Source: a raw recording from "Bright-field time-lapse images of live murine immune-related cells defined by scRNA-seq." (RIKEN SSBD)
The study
The depositors filmed single live mouse cells in bright field, then isolated each with an automated cell picker and assigned its type by single-cell RNA sequencing. One set covers three cell lines (T cell, leukemia, hematopoietic progenitor); the other, which includes this movie, covers primary peripheral blood mononuclear cells (CD4+ T, CD8+ T and B cells).

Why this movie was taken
It is one of many single-cell recordings linking label-free images to a sequenced cell type. It shows one primary CD4+ T cell. There is no fluorescent marker: grey level is optical contrast and depends on focus. Nikon Ti2-E inverted microscope, 20x objective, one focal plane; 30 frames, 1 min apart, 0 to 29 min. The field is a 32 x 32 µm crop, enlarged 4x (bicubic) to 0.08 µm per pixel from 0.32 µm, so fine detail is limited; contrast is fixed and no frames were dropped or averaged. The crop appears to be re-centred on the cell in each frame (inferred), so travel cannot be read. No treatment or control is recorded; medium, temperature and substrate are unknown. It was not chosen for any event and may be uneventful.

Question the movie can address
What do the outline, size and internal bright-field texture of this cell look like over 29 min, and do they change?

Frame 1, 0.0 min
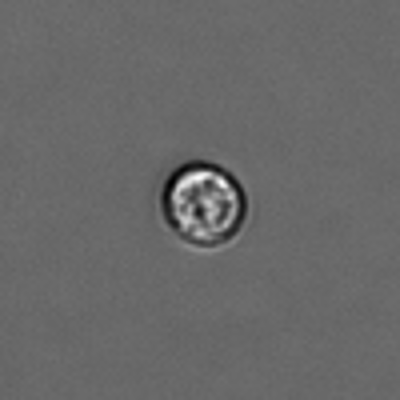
This CD4+ T cell is a circulating helper lymphocyte, which in blood is usually small and metabolically quiet: a large nucleus nearly fills the cell, leaving a thin shell of cytoplasm with a few mitochondria. In quiescent mouse T cells the chromatin is compact and concentrated near the nuclear edge [PMC11164909]. Beneath the membrane, an actin cortex tied down by ERM proteins holds tension and supports short microvilli, too fine to resolve here [PMC7073024]. From other work, chemokine can polarize such a cell into a leading edge and a trailing uropod within a few minutes [PMC12457651], and antigen receptor engagement makes it spread and, over many hours, enlarge. The recording asks whether an isolated cell, with no known stimulus, keeps its shape, size and internal texture for half an hour, so that its appearance can be linked to its sequenced identity.

At the start the cell is unpolarized and rounded but slightly oval. It measures about 6.8 µm across on average, roughly 6.5 by 7.0 µm, as expected for a small resting lymphocyte, and its smooth edge carries no lamellipodium, uropod or bleb. The cell is therefore probably an imperfect sphere with no strong local difference in cortical tension. The mottled interior probably comes largely from clumped chromatin, with organelles above and below contributing, but without a label no patch can be assigned. The sharp, refractile border suggests an intact membrane, though it does not prove viability.

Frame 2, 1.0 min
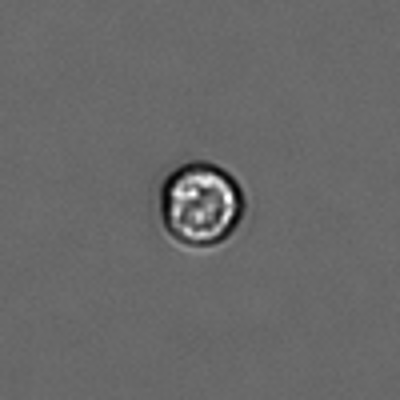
The T cell keeps its size and stays unpolarized, but its internal pattern has been almost wholly replaced within a minute. The scattered clumps have given way to a nearly continuous bright band under the edge around a greyer centre, with a bright bar reaching inward from one flank. In interphase nuclei, chromatin domains usually shift by only a fraction of a micron in this time, so wholesale chromatin remodelling is unlikely. More probably the cell, if loosely attached, rolled or its nucleus turned, bringing another face into the focal plane; a small focus change could contribute. The bar might be cytoplasm in a nuclear indentation, where lymphocytes often keep their centrosome and Golgi, but that is a guess.

The outline has become rounder overall: the cell's two widths differed by about 0.5 µm at the start and now differ by only about 0.1 µm. It is still flattened beside the bar and faintly angular on the opposite side. A slightly oval body seen more nearly end-on would look rounder in this way, which fits rolling, although cortical tension rounding the cell up cannot be excluded; no protrusion has formed.

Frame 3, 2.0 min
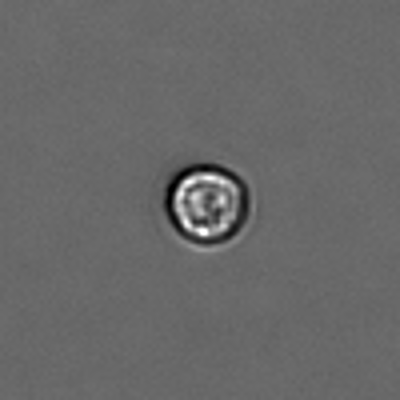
The T cell stays round, unpolarized and about 7 µm across, while its interior again presents a different pattern. The inward bar is gone, and two paler patches flank a darker core. A second wholesale change within a minute favours a turning cell over restructured chromatin. No motor activity is needed: thermal motion alone should turn a free sphere this size in watery medium by tens of degrees per minute, though contact with the substrate would slow it. If that is the cause, the cell is only weakly attached. Active nuclear movement or a focus shift remains possible.

The bright band under the edge persists while the contents inside it change. It may therefore reflect lensing by the rounded cell body as much as a cytoplasmic shell, so it should not be read as cytoplasm alone. The flattened flank has rounded out and a slight shoulder now sits elsewhere on the edge, fitting either rotation of an imperfect sphere or small cortical fluctuations; no protrusion has formed.

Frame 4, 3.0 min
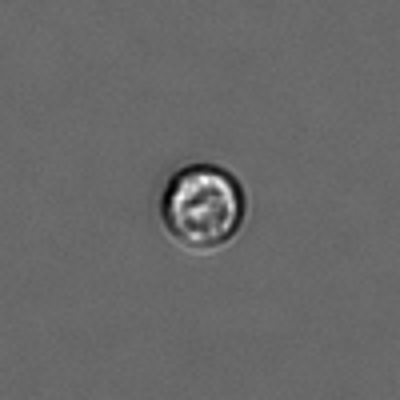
The T cell is now at its roundest so far, its two widths agreeing to within about 0.1 µm, so it gives no sign of cortical yielding or polarization. Its rim is optically uneven: along one side the dark edge has faded and the bright band beneath it is broken, while on another flank the rim is thick, with a nick on its inner border. The faded side has been the palest part of the rim at every minute so far, although the cell has apparently turned in between. That bias is therefore probably set by the illumination, and only this minute's extra fading needs a cause in the cell, such as a slight tilt or height change. The nick indents the bright inner band but not the outer edge, so it reflects the contents or how they bend light more than a pulled-in membrane. The cell remains about 7 µm across, with no bleb or lamellipodium.

The interior has rearranged a third time, now with an oblique dark band beside a pale central patch, which still fits turning. If the extra fading is a cortical bulge, that side should swell outward; if it is tilt, the rim should recover without any bulge.

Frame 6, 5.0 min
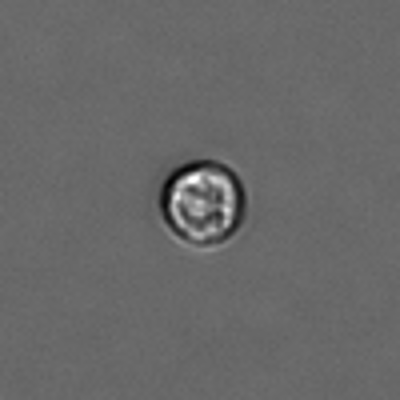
The T cell, or at least its contents, turned slowly in the plane of view through this interval, by about 15° in each of two successive minutes and in the same sense. The pale central patch, the darker material around it and irregularities of the bright inner band were carried round together, so the pattern that seemed to change at each step is largely one view slightly rotated. Such small angles are well within what thermal motion could give a loosely attached cell, with no motor activity needed.

The side where the edge had faded did not yield. Its inner band became continuous again and its rim darkened a little without bulging, which favours a passing tilt or focus effect over a weakened cortex. It is still the palest part of the rim, as before.

On the nicked flank, the bright interior narrowed toward the adjoining pole, then opened into a flattened facet as that pole broadened again. These changes lie on the inner border of the rim. The outer edge stayed round, with its widths differing by less than 0.2 µm, so they do not show the membrane being pulled in by actomyosin; turning with slight tilt of an uneven interior explains them more simply. The cell remains about 7 µm across, without a lamellipodium or uropod.

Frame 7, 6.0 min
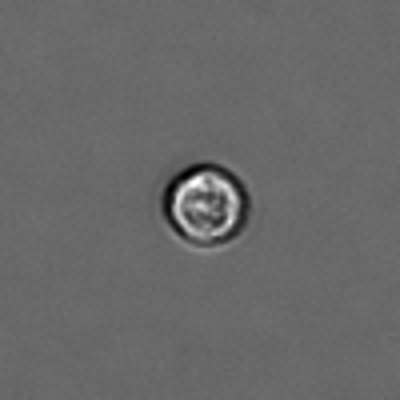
The T cell now keeps nearly the same orientation while its edge shifts slightly, which modestly favours small cortical reshaping over another large turn. The bright area beside the inner facet and the pale central patch with its dark surroundings are still in the same places, so neither cell nor nucleus rotated much in the plane. Yet the outline went from almost round to about 0.4 µm longer than wide, and the bright interior at the pole next to the facet narrowed again into a blunt peak. Cortical actomyosin tension could produce such a change, although a slight tilt of an uneven body could redraw both the outline and the inner band.

The band under the edge is also more even, setting off a rounder, mottled core. That core may be mostly nucleus, but lensing by the cell body prevents its border from being taken as the nuclear envelope. The cell remains about 7 µm across and unpolarized, and the narrowed pole has not extended into a protrusion.

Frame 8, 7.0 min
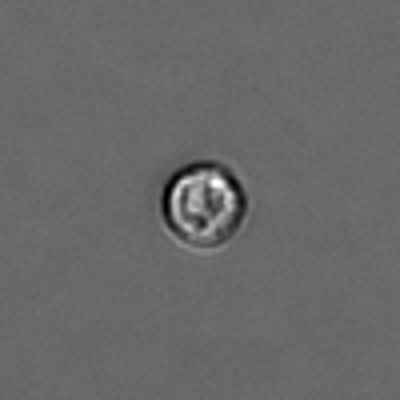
The T cell has turned in the plane of view by roughly 50° within a minute, after a minute of near stillness, continuing in the same sense as at 3–5 min. The contents were carried round more than replaced: the bright area beside the inner facet has become the bright spot under the edge, and the pale central patch has become the broad pale wedge between dark bands. This is the clearest evidence yet that the changing texture comes from rotation and that the material is stable beneath it. Because the nearly round outline gives little to track, rotation of the nucleus and contents inside a stationary cortex remains possible.

The facet moved with the rest, as expected if it belonged to an uneven interior and not to a patch of contracting cortex.

On one flank the inner bright band now runs nearly straight, set back from a fainter rim, leaving a grey crescent about 0.3 µm wider than the rim was on that side's counterpart before the turn. This may be a cap of cytoplasm beside an off-centre nucleus, where lymphocytes often gather organelles, but a tilted edge could produce it too. An off-centre nucleus should carry the crescent around as the cell turns. The outline remains about 7 µm across, without a bleb or lamellipodium.

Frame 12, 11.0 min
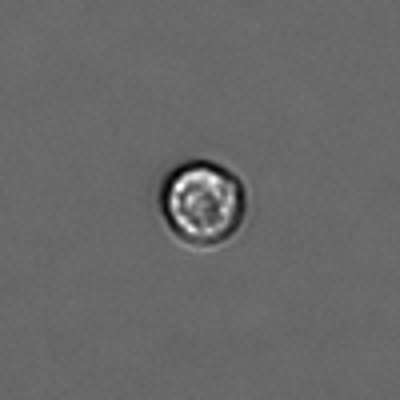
The T cell keeps turning in irregular steps, and one of them carries the whole cell. It held its orientation from 7 to 8 min, where it was clearly oval, about 0.6 µm longer than wide. By 9 min a pale central patch and its neighbouring dark spot had moved round by about 30°, and the oval outline had moved round by 20–30° in the same sense. Contents and surface moving together favour rotation of the cell over a nucleus turning alone. A different pattern follows at 10 min and largely holds to 11 min.

The grey crescent thins at 8 min and fades by 9 min; a similar one opens at 10 min some 30–40° back from its 7 min place, against the direction of the turn, then narrows at 11 min. A cytoplasmic cap carried rigidly by an off-centre nucleus should have gone the other way, so these are probably different regions, or one redrawn by tilt.

By 11 min the cell has a small, sharp shoulder beside a flattened flank, standing out by only about 0.1 µm. A local cortical bulge or a surface irregularity turned into profile could each produce it; if it is a growing protrusion, it should lengthen. The core is finely mottled and ringed by bright beads, which could be organelles or lensing. The cell remains about 7 µm across and unpolarized.

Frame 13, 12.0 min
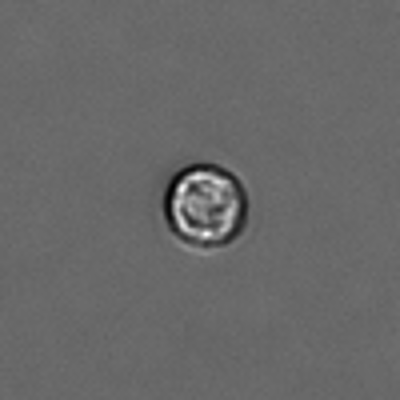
The T cell did not extend the small shoulder seen a minute ago. The shoulder has subsided into a smooth, slightly oval edge, which argues against a growing protrusion. A brief cortical bulge that was pulled back, or a surface irregularity that turned out of profile, would each explain this. The inner bright band still bends at about the same place, so the underlying unevenness may not have gone completely.

The cell has also held its orientation. Although the fine mottling now reads as a paler centre partly bordered by dark patches and a dark arc, the layout still overlaps that of a minute ago and closely resembles the one at 10 min. A small tilt or height change away and back would do this, and stable material beneath it would account for the return. Most of the bright beads have merged into a smoother band with one bright spot near a pole. Stable organelles would not be expected to fuse this way, so the beads were probably at least partly lensing. The cell remains about 7 µm across and unpolarized.

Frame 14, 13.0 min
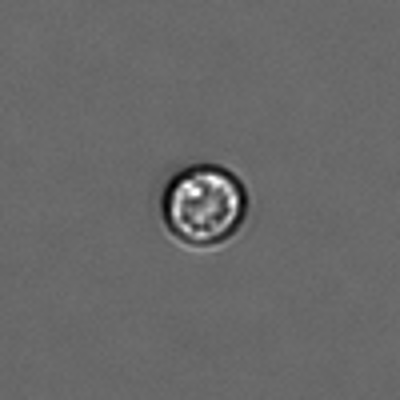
The T cell has probably turned again, bringing a compact, strongly refracting region into focus just inside one flank. A very bright spot about 0.5–1 µm across now sits there, where a minute ago there was only a dark patch beneath a continuous inner band. Next to it the band is broken by a small dark notch, and the outer edge is slightly flattened. This could be a shallow surface fold focusing light, or a vesicle, lipid droplet or organelle cluster in a nuclear indentation; bright field cannot separate them. A discrete organelle should remain traceable as the cell turns, whereas a lensing spot should fade with small changes in tilt or height.

The bend in the band left by the earlier shoulder has smoothed out, again without a protrusion. Dark patches now ring a paler centre, which may be condensed chromatin near the nuclear edge, though that is a guess. The cell remains about 7 µm across and unpolarized.

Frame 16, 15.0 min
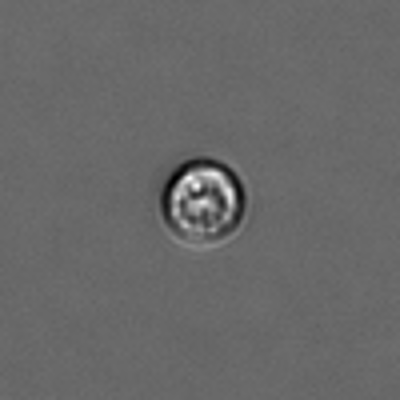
The T cell probably holds a discrete refractile structure near one flank, because the bright spot that appeared at 13 min dims at 14 min and returns at 15 min within about 0.3 µm of the same place. It is now smaller and rounder, with a dark crescent on its inner side, as a vesicle, lipid droplet or organelle cluster moving slightly through focus might look. A persistent surface fold is still possible, and two different structures could have occupied that spot in turn. The rest of the interior also kept its orientation, closely from 13 to 14 min and more loosely to 15 min, even though the pale centre first condensed into an oval and then branched between dark patches.

At the pole roughly opposite, the dark rim has faded almost completely and a small grey patch interrupts it. This is the same side of the view that faded at 3 min and has been the palest part of the rim throughout, although the cell has turned since, so the bias probably comes from the illumination. Only the extra fading needs a tilt or height change. A shallow membrane bulge would need to persist or grow. The cell remains about 7 µm across and unpolarized.

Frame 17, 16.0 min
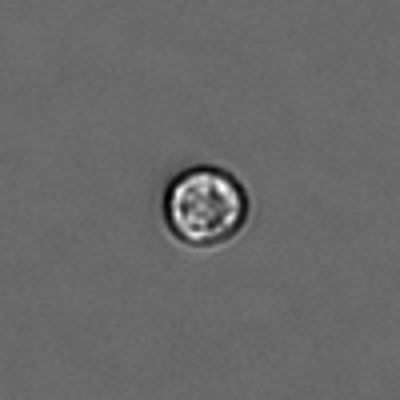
The T cell has probably turned out of the plane or shifted slightly in height again, since its interior was replaced and the faded pole changed within the same minute. That pole is back to a continuous though greyer rim, its usual state in this recording, and has not bulged outward. This supports a passing tilt or focus effect over a growing bleb, although a tiny bulge that quickly retracted cannot be excluded. The lasting greyness of that side is probably optical and says nothing about its cortex.

The bright spot and its dark crescent are gone from their flank, with no clear counterpart elsewhere. A vesicle or lipid droplet carried out of focus would vanish this way, but so would a lensing fold, so the case made at 15 min for a discrete structure is now weaker. The branched pale centre has given way to a grey, finely mottled core with dark patches around its margin. Compact chromatin in quiescent mouse T cells does gather near the nuclear edge [PMC11164909], but these patches cannot be identified without a label. The cell stays about 7 µm across and unpolarized.

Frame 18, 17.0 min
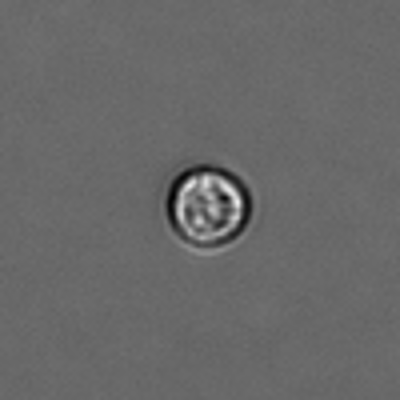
The T cell probably turned or tilted only a little this minute, because part of its internal layout survives. Dark patches on three sides of the core can be roughly followed. One has compacted into a very dark spot and lies about half a micron from its earlier position, while another has hardly moved. A rigid in-plane spin would carry them all round together, so a small tilt, a slight height change or local movement inside the cell fits better. Their persistence favours real dense material, perhaps chromatin clumps near the nuclear edge, although the sharper contrast of one could come from focus alone.

Between them, the fine mottling has given way to an oblong pale centre and a separate bright spot near a pole. That spot is not clearly the one lost at 16 min. The edge has become slightly more even, and no side bulges, which further weakens the bleb interpretation offered at 15 min. The cell remains about 7 µm across and unpolarized.

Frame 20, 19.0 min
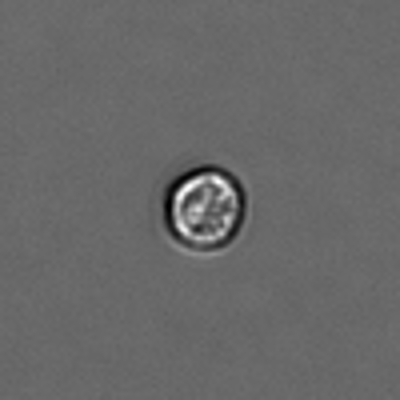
The T cell probably stayed nearly still for a minute and then turned or tilted more sharply, continuing its irregular stepwise motion. At 18 min the dark patches along one flank of the core still lay close to their 17 min positions, in one of the closest minute-to-minute matches so far, giving modest support to real dense material, possibly chromatin. The bright spot near the pole had dimmed roughly in place while a brighter bead appeared at the nearby edge. These may be separate features, so the change is not clear evidence of organelle transport.

By 19 min a new interior had replaced that layout, with a pale branched area between dark patches and a dark notch breaking the inner band on one flank. The outline changed in the same minute. The cell was already about 0.4 µm longer than wide at 18 min, and at 19 min it was about 0.3 µm longer, but its long axis lay nearly crosswise to the earlier one. An uneven cell presenting a different profile explains both changes most simply, since cortical contraction would have to relax one axis while squeezing the other. The cell remains about 7 µm across, with no lamellipodium or uropod; such slight elongation alone does not show polarization.

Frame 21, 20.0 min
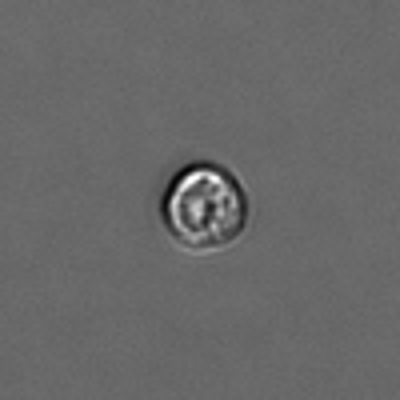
The T cell has become less even from side to side, with a compact core on one flank and a broader grey zone on the other, as an off-centre nucleus beside a cap of cytoplasm might look. The pale patch stays in nearly the same place while a dark bar appears along its inner side, so a wholesale spin is less likely this minute than a tilt or local rearrangement. The bright band remains strong around the core but breaks up across the grey zone.

The edge changes on that same side: it fills out by about 0.2–0.3 µm into a low, rounded shoulder beside a flattened, faintly indented stretch. The rim is pale along that stretch, but this side of the view is the palest in every frame, so the paleness is mostly optical. A shallow bulge where the cortex has yielded would fit, with cytoplasm filling it, but so would an uneven cell tilted through focus. A true bulge should persist or grow. The slight elongation at 19 min has already gone, and the cell, still about 7 µm across, has no distinct bleb, lamellipodium or uropod.

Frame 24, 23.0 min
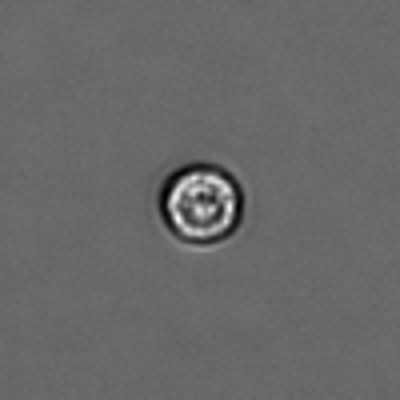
The T cell did not keep the low shoulder of 20 min. Within a minute that side drew back to a nearly round edge and the broad grey zone beside it shrank, which argues against a growing bulge. An uneven cell turning out of profile fits, and a brief cortical bulge pulled back by actomyosin would also fit.

From 21 to 22 min the interior turned little, yet a different stretch of the edge flattened, with a small dark notch in the rim and a broken inner band beneath, and the cell became about 0.5 µm longer than wide. With the contents nearly in place, this is one of the better cases for small cortical reshaping, although a tilt of an oval body could look alike. By 23 min the notch had gone and the elongation had halved, leaving a rounder cell with an even band around a centred core. An off-centre nucleus would look centred if the cell turned so that its cytoplasmic cap lay above or below it, but this is a guess, and a height change could also even out the band.

The core now holds paired dark spots beside pale patches, with no clear counterparts a minute earlier. The cell remains about 7 µm across and unpolarized, so these brief irregularities have not led to spreading or a lasting protrusion.

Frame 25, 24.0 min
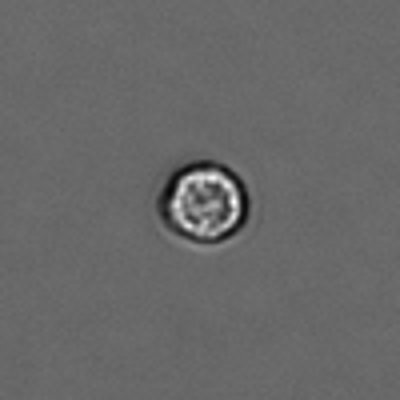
The T cell now carries a small blunt bulge on one flank, giving its outline a short peak where the edge was nearly circular a minute ago. The cell is about 0.5 µm longer along that axis but hardly changed across it. The bright inner band stays almost round and does not follow the peak, so the nucleus has probably not been pushed into it. The dark rim there is wider and greyer, as a shallow pocket of cytoplasm or a membrane ruffle might look. The cortex may have yielded or begun to push outward locally, but a surface ridge turned into profile could produce the same peak.

Turning remains likely because the paired dark spots have given way to a mottled core ringed by dark patches, and a pale bar now reaches the inner band at one pole. A bleb should round up and retract, whereas an early uropod should persist and lengthen. One peak does not establish polarization.

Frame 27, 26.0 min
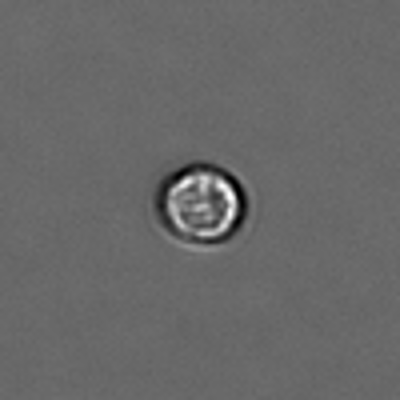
The T cell lost its blunt peak but stayed slightly elongated, so the flank was smoothed more than the cell was rounded. At 25 min the peak had flattened, yet the cell was still about 0.4 µm longer along nearly the same axis, with the rim on that flank still wide. A true early uropod should have lengthened. A bleb or ruffle retracted by cortical actomyosin would fit, but so would a surface ridge tilting out of profile; no rounded-up bleb stage was caught.

By 26 min the cell is at its most oval, about 0.8 µm longer than wide, having lengthened by roughly 0.35 µm in the last minute. The same flank swells again, more broadly and some 20–30° further round than the 24 min peak, with the rim wide and grey and the inner band also a little oval. The contents seem to have turned about 10° in each minute in that same sense. One broad surface unevenness carried round by a turning cell could therefore account for both swellings, although its near absence at 25 min requires tilt as well. Repeated local cortical yielding remains possible.

A pale central patch and a short bright bar at one pole can be roughly followed, although the bar has lengthened inward. It recalls the bar at 1 min, but nothing shows it is the same structure. The cell shows no lasting polarization.

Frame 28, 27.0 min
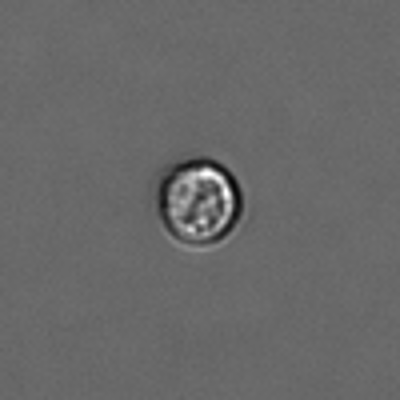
The T cell has probably turned again, because its oval profile and its interior changed together within a minute. It has shortened by roughly 0.6 µm along the 26 min long axis and lengthened by about 0.3 µm across it, leaving a nearly round outline. A slightly oval body turned to another view would do this. Cortical tension rounding the cell up at constant volume would also fit, but would not by itself explain why the bar and pale central patch are gone.

The contents are again uneven from side to side: a dark, clumped region lies toward one flank, while a paler grey zone with a single dark spot fills the other, where the inner band is faint. As at 20 min, this could be an off-centre nucleus beside a cap of cytoplasm, and the two bright spots near one pole might be organelles or lensing. The rim beside the grey zone is slightly flattened with a shallow nick, too small to count as polarization.

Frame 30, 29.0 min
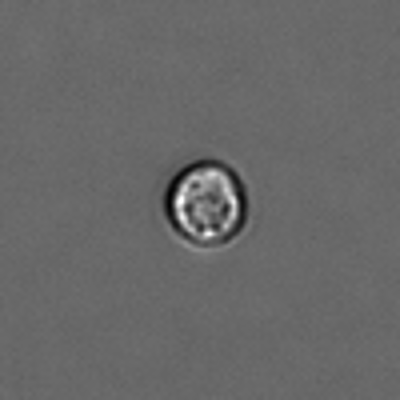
The T cell probably turned again by 28 min, then held its orientation more closely through the final minute. The side-to-side layout gave way to a rounded grey core with dark patches on both flanks, and by 29 min those patches lie nearly where they were. A paler zone now caps one pole, next to the flank that was grey at 27 min. A dark spot in the earlier zone may have become the streak, then the spot, in this cap. An off-centre nucleus beside a cytoplasmic cap could move this way, but the spot shifted less far round than the cap, so their identity is uncertain.

The inner band has also narrowed at the capped pole beside a slightly flattened edge; mild cortical tension or tilt could do this.

The recording ends with the cell still about 7 µm across and unpolarized. Over 29 min its texture changed repeatedly while its size held, with no lasting protrusion, spreading or division: behaviour compatible with a quiescent, weakly attached lymphocyte, though not proof of its activation state.

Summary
A blood CD4+ T cell is normally small and quiet, with a nucleus that nearly fills it and an actin cortex under tension that keeps it round. From other work, chemokine signals can polarize such a cell within a few minutes [PMC12457651], while antigen recognition makes it spread and later enlarge. This cell did neither: from 0 to 29 min its mean diameter stayed at 6.8 µm, varying by about 0.1 µm, without a lasting protrusion, lamellipodium or division. Two other CD4+ cells of the same set do put out and withdraw protrusions of one to several microns, so this one was comparatively inert.

Its internal pattern was repeatedly replaced within a minute (0–3, 13, 16, 19, 23, 27 and 28 min), between spells when the layout held (5–6, 7–8, 10–12, 13–14, 17–18 and 28–29 min). Some changes were in-plane turns of recognisable contents: about 30° over 3–5 min, 50° at 6–7 min and 30° at 8–9 min, the last with the oval outline turning too. Turning of a weakly attached cell, partly out of the plane, therefore probably explains most of the rest, although focus shifts or nuclear rotation could contribute. Small edge irregularities came and went: a 0.1 µm shoulder at 11 min, and bulges of 0.2–0.3 µm at 20 and 24 min, the last smoothed at 25 min before the same flank swelled again at 26 min. They could be cortical bulges pulled back or surface relief turning through profile. The cell's activation state and viability remain unproven.

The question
The movie answers this partly. It answers clearly for size and overall outline: the cell is rounded and about 7 µm across throughout, ranging from almost circular (1, 3 and 28 min) to slightly oval, with one width exceeding the other by about 0.5–0.8 µm (0, 8, 10, 22, 24 and 26 min). The internal texture plainly changes, from scattered clumps at 0 min to a ringed core at 6 min, a bright spot at 15 min, a lopsided layout at 20 min and a pale polar cap at 29 min. The pale stretch of rim is not a cell feature: it stays on the same side of the view in all frames while the cell turns, so it is probably set by the illumination. What changes inside the cell is only partly answered. Turning accounts for a few steps, but one unlabelled focal plane cannot separate turning, height change and true rearrangement in the others. Travel cannot be read from the re-centred crop.

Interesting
1. The cell turns in irregular steps. This could be thermal rotation, which should turn a free sphere of this size by some 40° per minute about each axis, interrupted by weak, transient adhesion, perhaps through microvilli. I am fairly confident of turning, but not of its cause. The traceable turns ran in the same sense, which could be chance or a weak flow. Tracking a surface-bound bead and a nuclear dye together in fast z-stacks would separate whole-cell from nuclear rotation; actin inhibition or a non-adhesive coating would test the cause.

2. A grey zone beside an off-centre core recurs (7, 10, 20 and 27 min), with a possible counterpart at 29 min. It might be one cytoplasmic cap holding the centrosome and Golgi, a built-in asymmetry before polarization. Confidence is low: the 7 and 10 min zones do not follow the direction of the turn, and three of the four lie next to the optically pale side. Nuclear, centrosome and Golgi labels in three dimensions would test it.

3. Edge bulges come and go within a minute (11–12, 20–21 and 24–26 min), and the outline sometimes changes while the contents hardly turn (5–6 and 21–22 min). They may be small blebs, ruffles or cortical adjustments, but confidence is low because they are no larger than the original sampling and tilt could mimic them. Membrane and F-actin imaging every few seconds, with and without myosin inhibition, would show whether they form and retract actively.

